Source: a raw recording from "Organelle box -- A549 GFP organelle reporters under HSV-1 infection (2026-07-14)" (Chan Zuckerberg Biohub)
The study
Live A549 human lung adenocarcinoma cells, each well carrying one GFP-tagged organelle marker, are left uninfected or infected with mCherry-tagged herpes simplex virus 1 (HSV-1) at MOI 3 and imaged on a spinning-disk confocal.

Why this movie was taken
It is one of many fields in a collection pairing organelle reporters with label-free imaging, with and without virus. For this marker there are 32 infected fields (wells C1, D1) and 16 uninfected (A1, B1). It was not chosen for what it shows and may be uneventful. Four panels show one field: top left, GFP-NCLN (endoplasmic reticulum marker), a maximum projection that may not span the cells' whole depth; top right, label-free phase, one plane; bottom left, viral mCherry, which fills infected cells, one plane; bottom right, Hoechst (DNA), one plane. There are 6 frames, at 0, 3, 6, 9, 12 and 15 h after virus addition; 0.351 µm per pixel. Cells can move, divide or detach unseen between frames. Fluorescence is reduced in size, with fixed contrast and gamma 0.7; the brightest parts can saturate. Bleaching, drift and focus are uncorrected. Fields of one well may overlap and are not independent replicates.

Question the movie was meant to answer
What, if anything, changes over 15 h in the NCLN reporter, cell shape, viral mCherry and nuclear DNA stain, and when, compared with uninfected fields?

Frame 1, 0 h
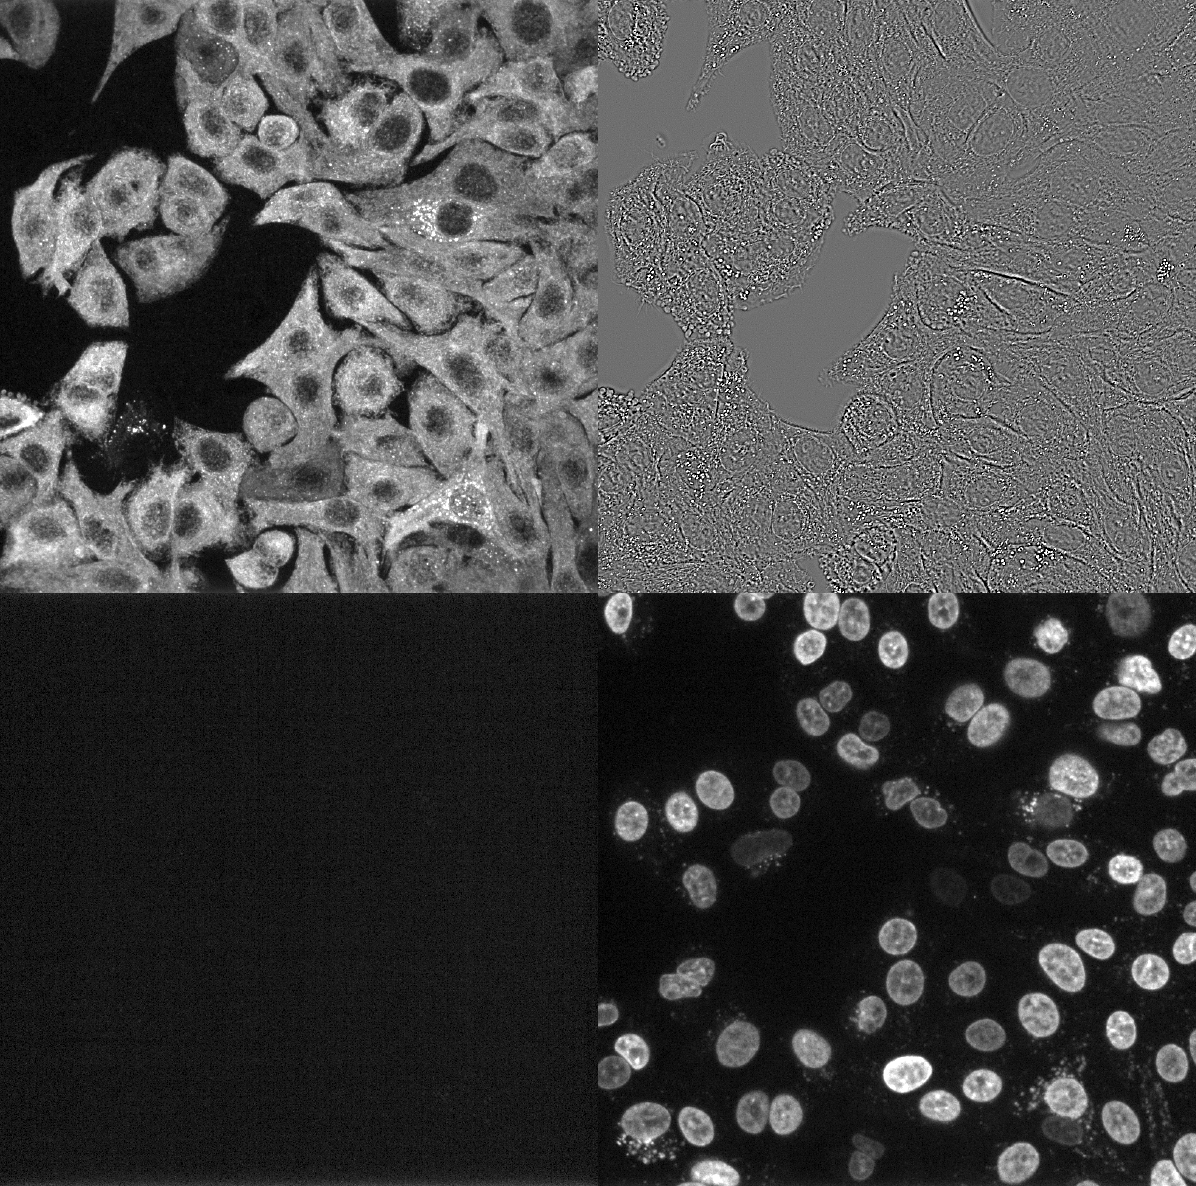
A549 cells, an epithelial line from human lung adenocarcinoma, carry GFP on NCLN (nicalin), an ER membrane protein. Other work places it with TMEM147 and NOMO in a complex that helps the translocon insert multi-pass membrane proteins. The reporter therefore marks the ER and part of its membrane-protein machinery. HSV-1 normally delivers its genome through nuclear pores, transcribes and replicates it in the nucleus, and makes its envelope glycoproteins at the ER, so infection could disturb both compartments. mCherry will report when viral gene expression becomes detectable in each cell.

At 0 h no cell shows mCherry above background, as expected before viral proteins are made. Most cells are spread and attached in a sheet with open gaps; a few are rounded. NCLN fills the cytoplasm diffusely and leaves the nuclei dark, consistent with a dense ER whose tubules are not resolved here. Most nuclei are smooth interphase ovals with textured chromatin; their differing Hoechst intensity may reflect dye uptake, DNA content or focal plane. A few cells have bright cytoplasmic granules in the GFP and Hoechst channels, one with almost no diffuse NCLN. These are probably autofluorescent or dye-loaded lysosomes, and since they predate viral expression, they should not later be read as infection.

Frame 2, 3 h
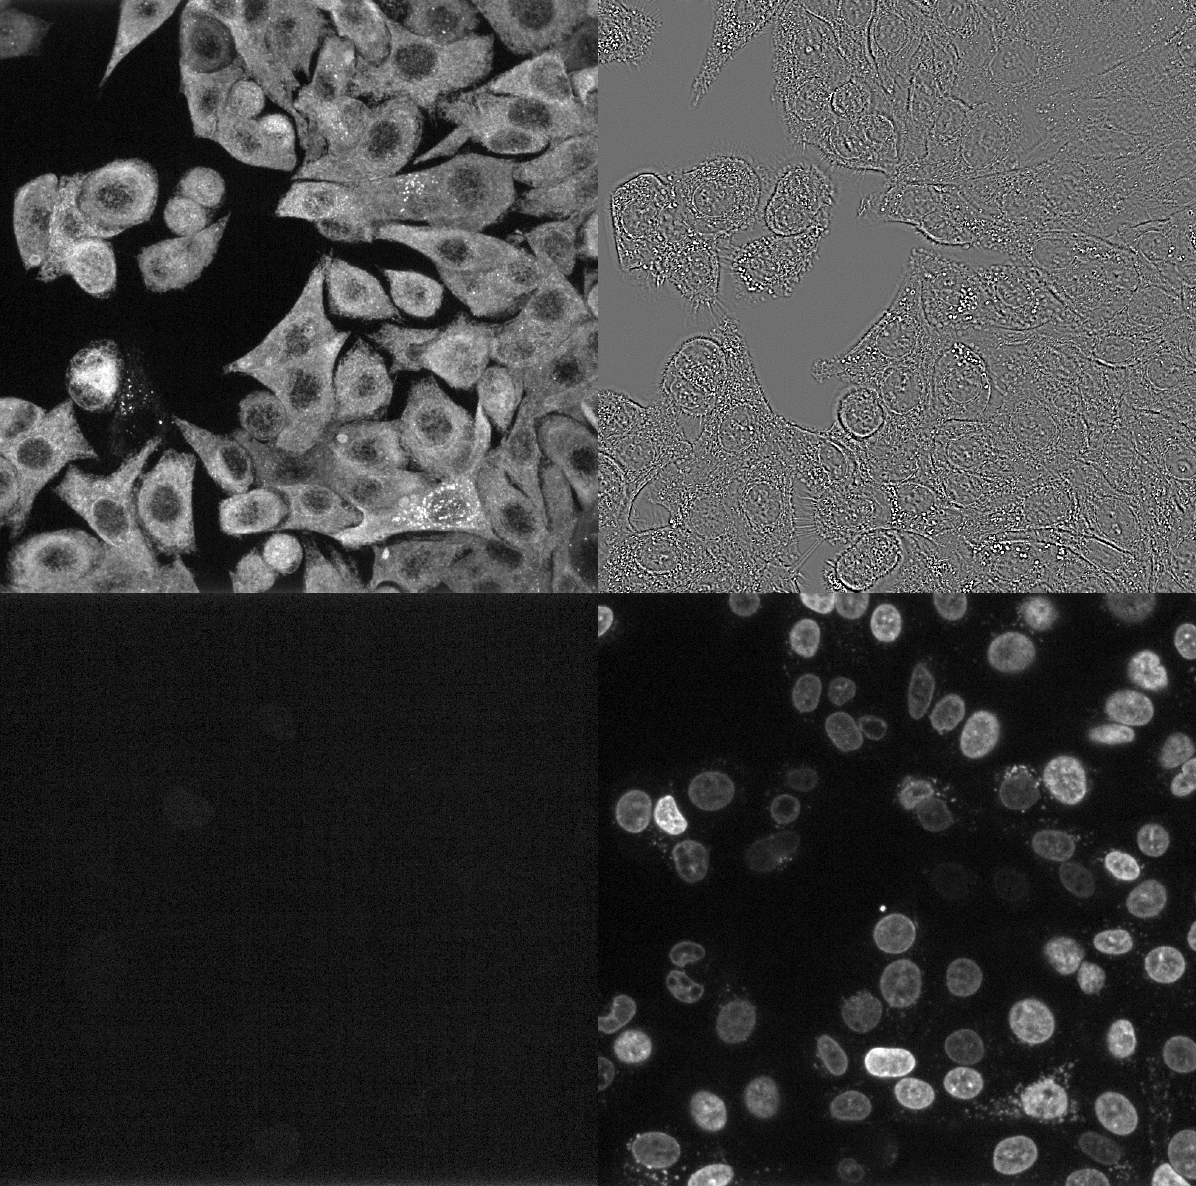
Viral gene expression has become just detectable: three small, rounded cells show very faint mCherry, one of them in a closely paired set in the isolated upper cluster, and a large binucleate cell sits at the detection limit. mCherry must be translated and mature before it glows, so dark cells may also be infected. Two of the positive cells have small nuclei with a Hoechst rim and a dim centre. Several mCherry-dark nuclei are also smoother and rim-bright. This fits early chromatin displacement by growing viral replication compartments, which in other cells enlarge from about 4 h (PMC6832731), although a focal shift could contribute.

Cells at the gaps have contracted, pulling apart and leaving retraction fibres, probably as adhesion and actin tension change. Ordinary motility is a weak explanation: over the same 3 h NCLN-covered area fell by about a tenth here but grew in three uninfected fields. The binucleate cell, spread at 0 h, has rounded up, and its NCLN is now concentrated between two indented nuclei, suggesting that the ER was gathered centrally; added thickness would also brighten the projection. Elsewhere NCLN still fills the cytoplasm, so there is no general ER change yet.

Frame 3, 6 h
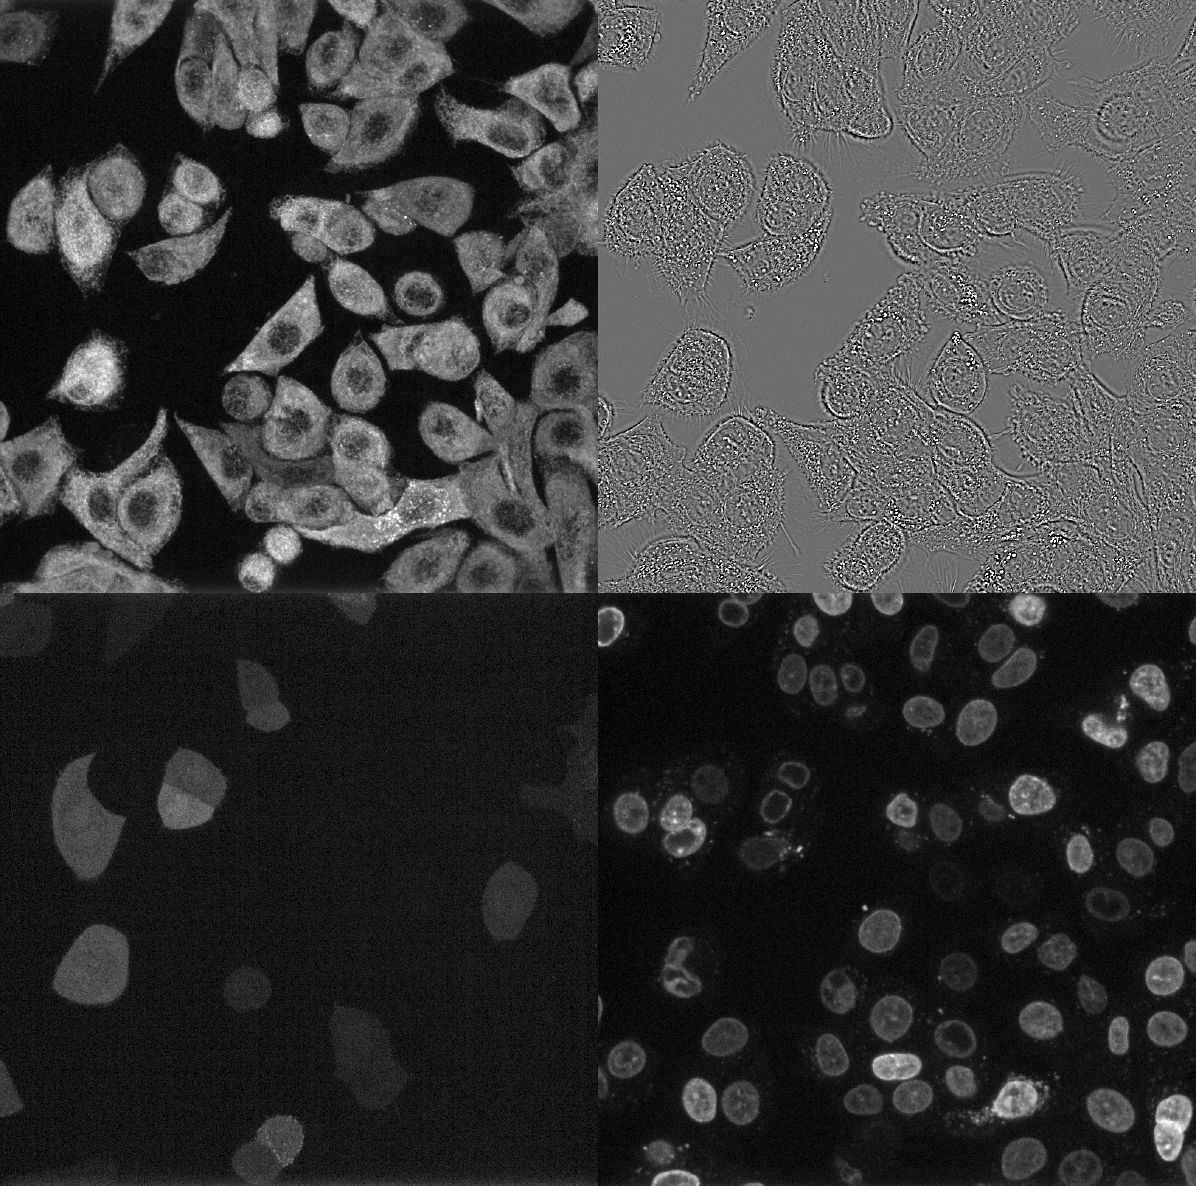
Viral expression has clearly risen between 3 and 6 h: about seventeen cells or cell bodies now make mCherry, at very different levels. Onset in single cells can differ by more than 3 h in other HSV-1 work (PMC5671993). Several positive cells have hollow nuclei with Hoechst pushed into a rim, most clearly the upper pair, strengthening the link to replication compartments. Those two neighbours differ in mCherry with a sharp border, so their cytoplasms are not freely mixed.

Beside them, however, two cells that were separate at 3 h now form one body: a textured and a hollow nucleus touch inside even mCherry and unbroken NCLN. They have probably fused, though one cell overlying the other is possible. Viral glycoproteins can fuse cells, but HSV-1 infections rarely do so (PMC5962101).

Across the sheet, including mCherry-dark cells, NCLN has shrunk into compact, separated bodies, and its covered area is down about a quarter since 0 h while it grew in uninfected fields. Real gaps have opened, but phase shows cells wider than their NCLN, and in the upper and lower pairs mCherry also extends beyond it. The ER has probably drawn in around the nucleus, leaving ER-poor edges, although thin margins could fall below detection. The rounded binucleate cell's central NCLN concentration has spread out again, so that gathering was partly reversible.

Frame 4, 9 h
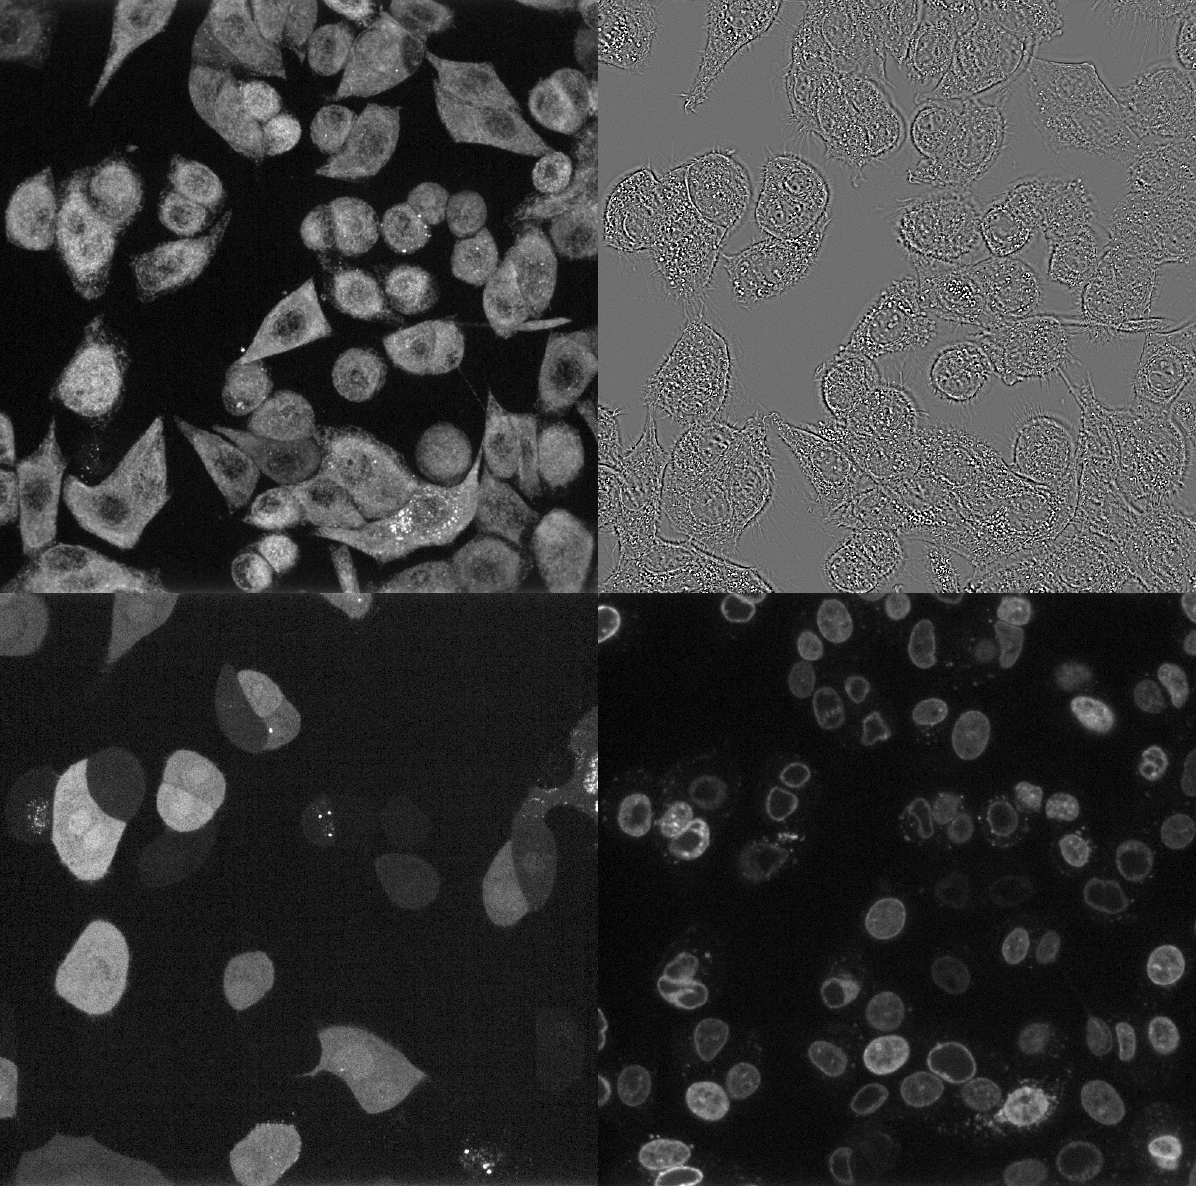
Viral gene expression has accelerated: cells already positive are much brighter, and additional, mostly faint cells bring the total to about twenty-five. The upper pair has nearly equalised, consistent with the later-starting cell catching up; new positives could be slow primary infections or early spread. mCherry is now higher in several nuclei than in the surrounding cytoplasm, which may reflect nuclear entry or cytoplasmic exclusion by organelles. Bright mCherry puncta in otherwise faint cells could be lysosomal material.

Hollow nuclei have risen to about a fifth of those measured, against almost none in uninfected fields, so the change is viral rather than a staining or focus effect shared by all wells. The large lower positive cell's nucleus has widened to a thin Hoechst rim, strengthening the replication-compartment reading. A second, still textured nucleus lies in the same even mCherry; the two nuclei belonged to neighbouring cells at 0 h, so this body is probably another fusion.

Its NCLN has spread to fill most of its outline, while several mCherry-dark cells have rounded and others remain angular. ER compaction therefore does not simply track viral expression.

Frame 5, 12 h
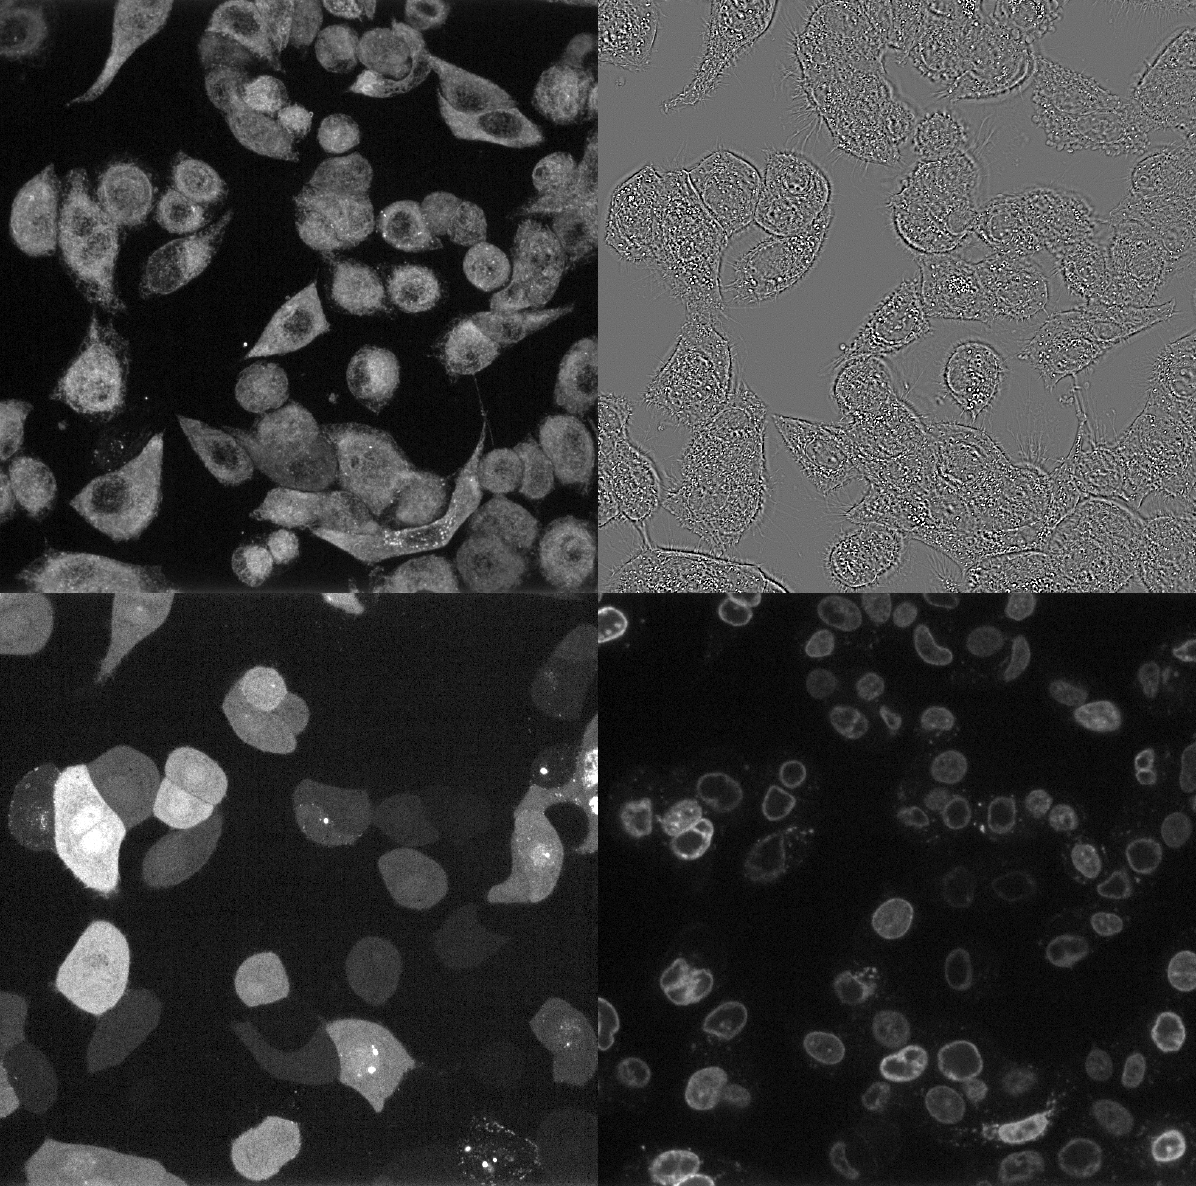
Viral gene expression is spreading through the population and intensifying: nearly forty cells now contain mCherry, and the brightest body, formed from two island cells, has become much brighter, especially in its two nuclei. Many newly positive cells are faint. They may be slow primary infections or recipients of progeny virus, since 12 h allows some second-round infection. In the upper trio, the dim crescent-shaped cell has roughly tripled its mCherry and overtaken its smaller neighbour, yet borders remain, favouring catch-up over fusion there. Elsewhere a faint punctate cell and its dark neighbour with two nuclei, separated by an NCLN seam at 9 h, now share nearly even mCherry and continuous NCLN, so fusion is likely in that group.

One newly positive crescent-shaped cell in the lower cluster probably contains the nucleus that changed from textured to hollow, with a bright Hoechst rim, as expected if replication compartments displace chromatin.

NCLN persists, but its distribution changes differently between cells. The isolated round cell has just switched on mCherry, and its NCLN now lies mostly to one side of the nucleus. The large left-hand positive cell has patchier NCLN with mCherry reaching beyond it. Infection may be rearranging the ER here, but rounding or nuclear displacement could contribute, and mCherry-dark cells also reshape.

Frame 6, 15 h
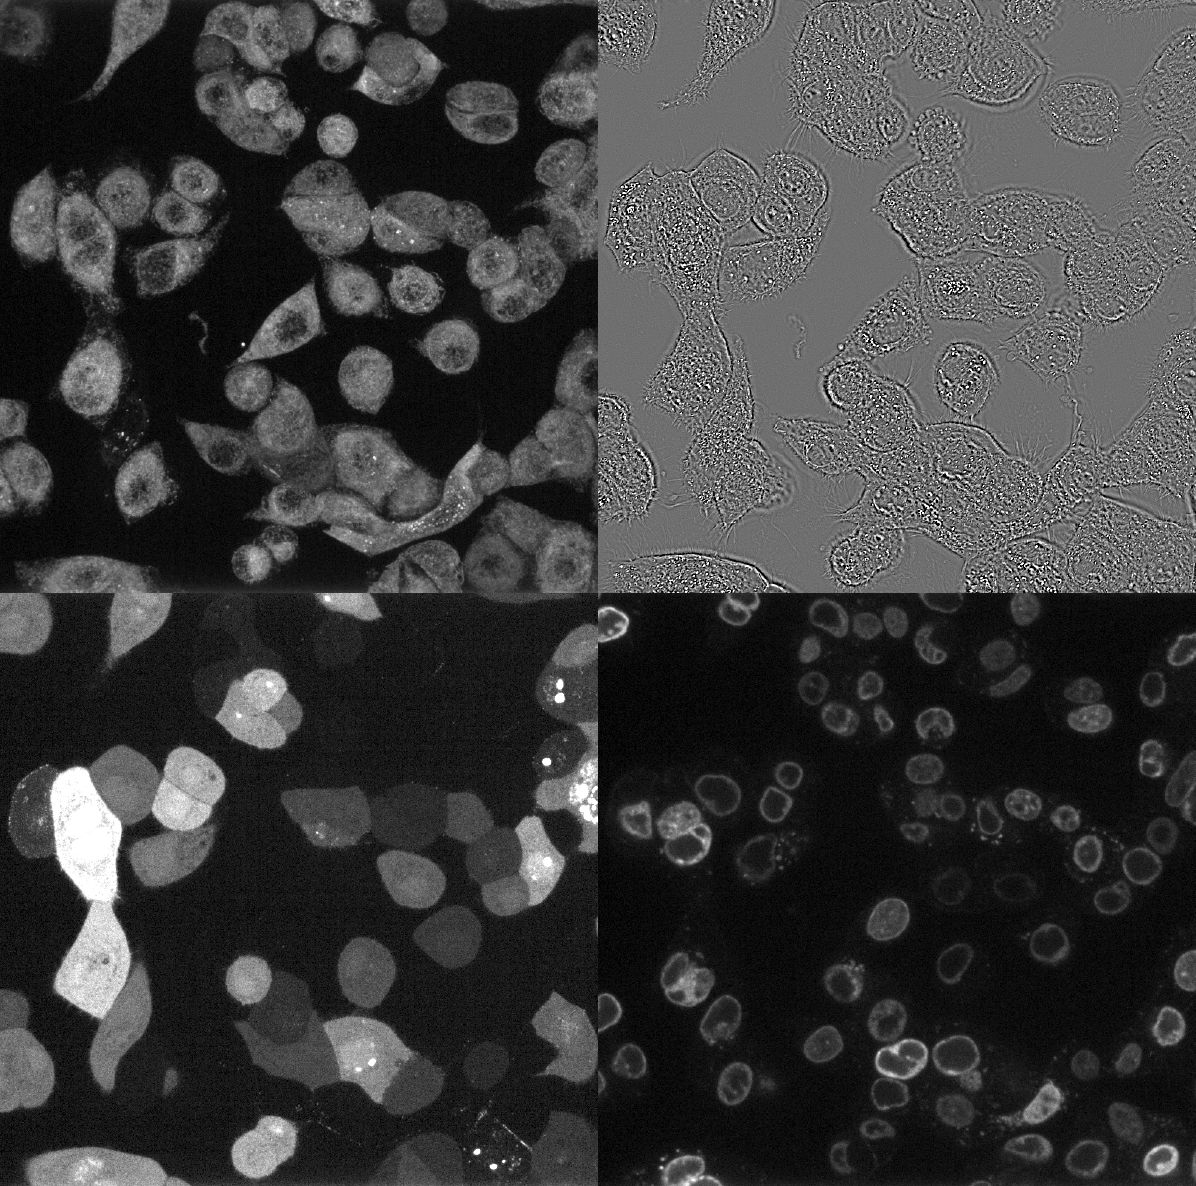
Viral expression is still climbing and recruiting late cells: nearly fifty cells now contain mCherry. Cells that were faint at 12 h are clearly brighter, the brightest binucleate body has saturated, and very faint signal has appeared in the upper cluster and lower sheet. Progeny virus could explain some late starters, but so could slow primary infection. The upper trio still has distinct levels and borders, so fusion is local rather than general.

A faintly positive angular cell has rounded as its mCherry rose, consistent with infection weakening adhesion. The spread pair at upper right contracted while mCherry-dark, and an angular lower-left cell did so at the detection limit. They may be infected before clear expression: NCLN-covered area is down about 40% since 0 h but up by a quarter or more in uninfected fields. HSV-1 is known to repress integrin-adhesion genes by 8 h (PMC7925104), a plausible cause.

NCLN condenses with these cells and persists even at high viral expression, but its total signal is down to about 40% of the start, while uninfected fields keep 90% or more. That may mean reporter loss, as viral host shutoff would predict, though a maximum projection undercounts thick, rounded cells. Over two-fifths of measured nuclei are hollow. Most infected cells stay attached, so 15 h shows no general lysis.

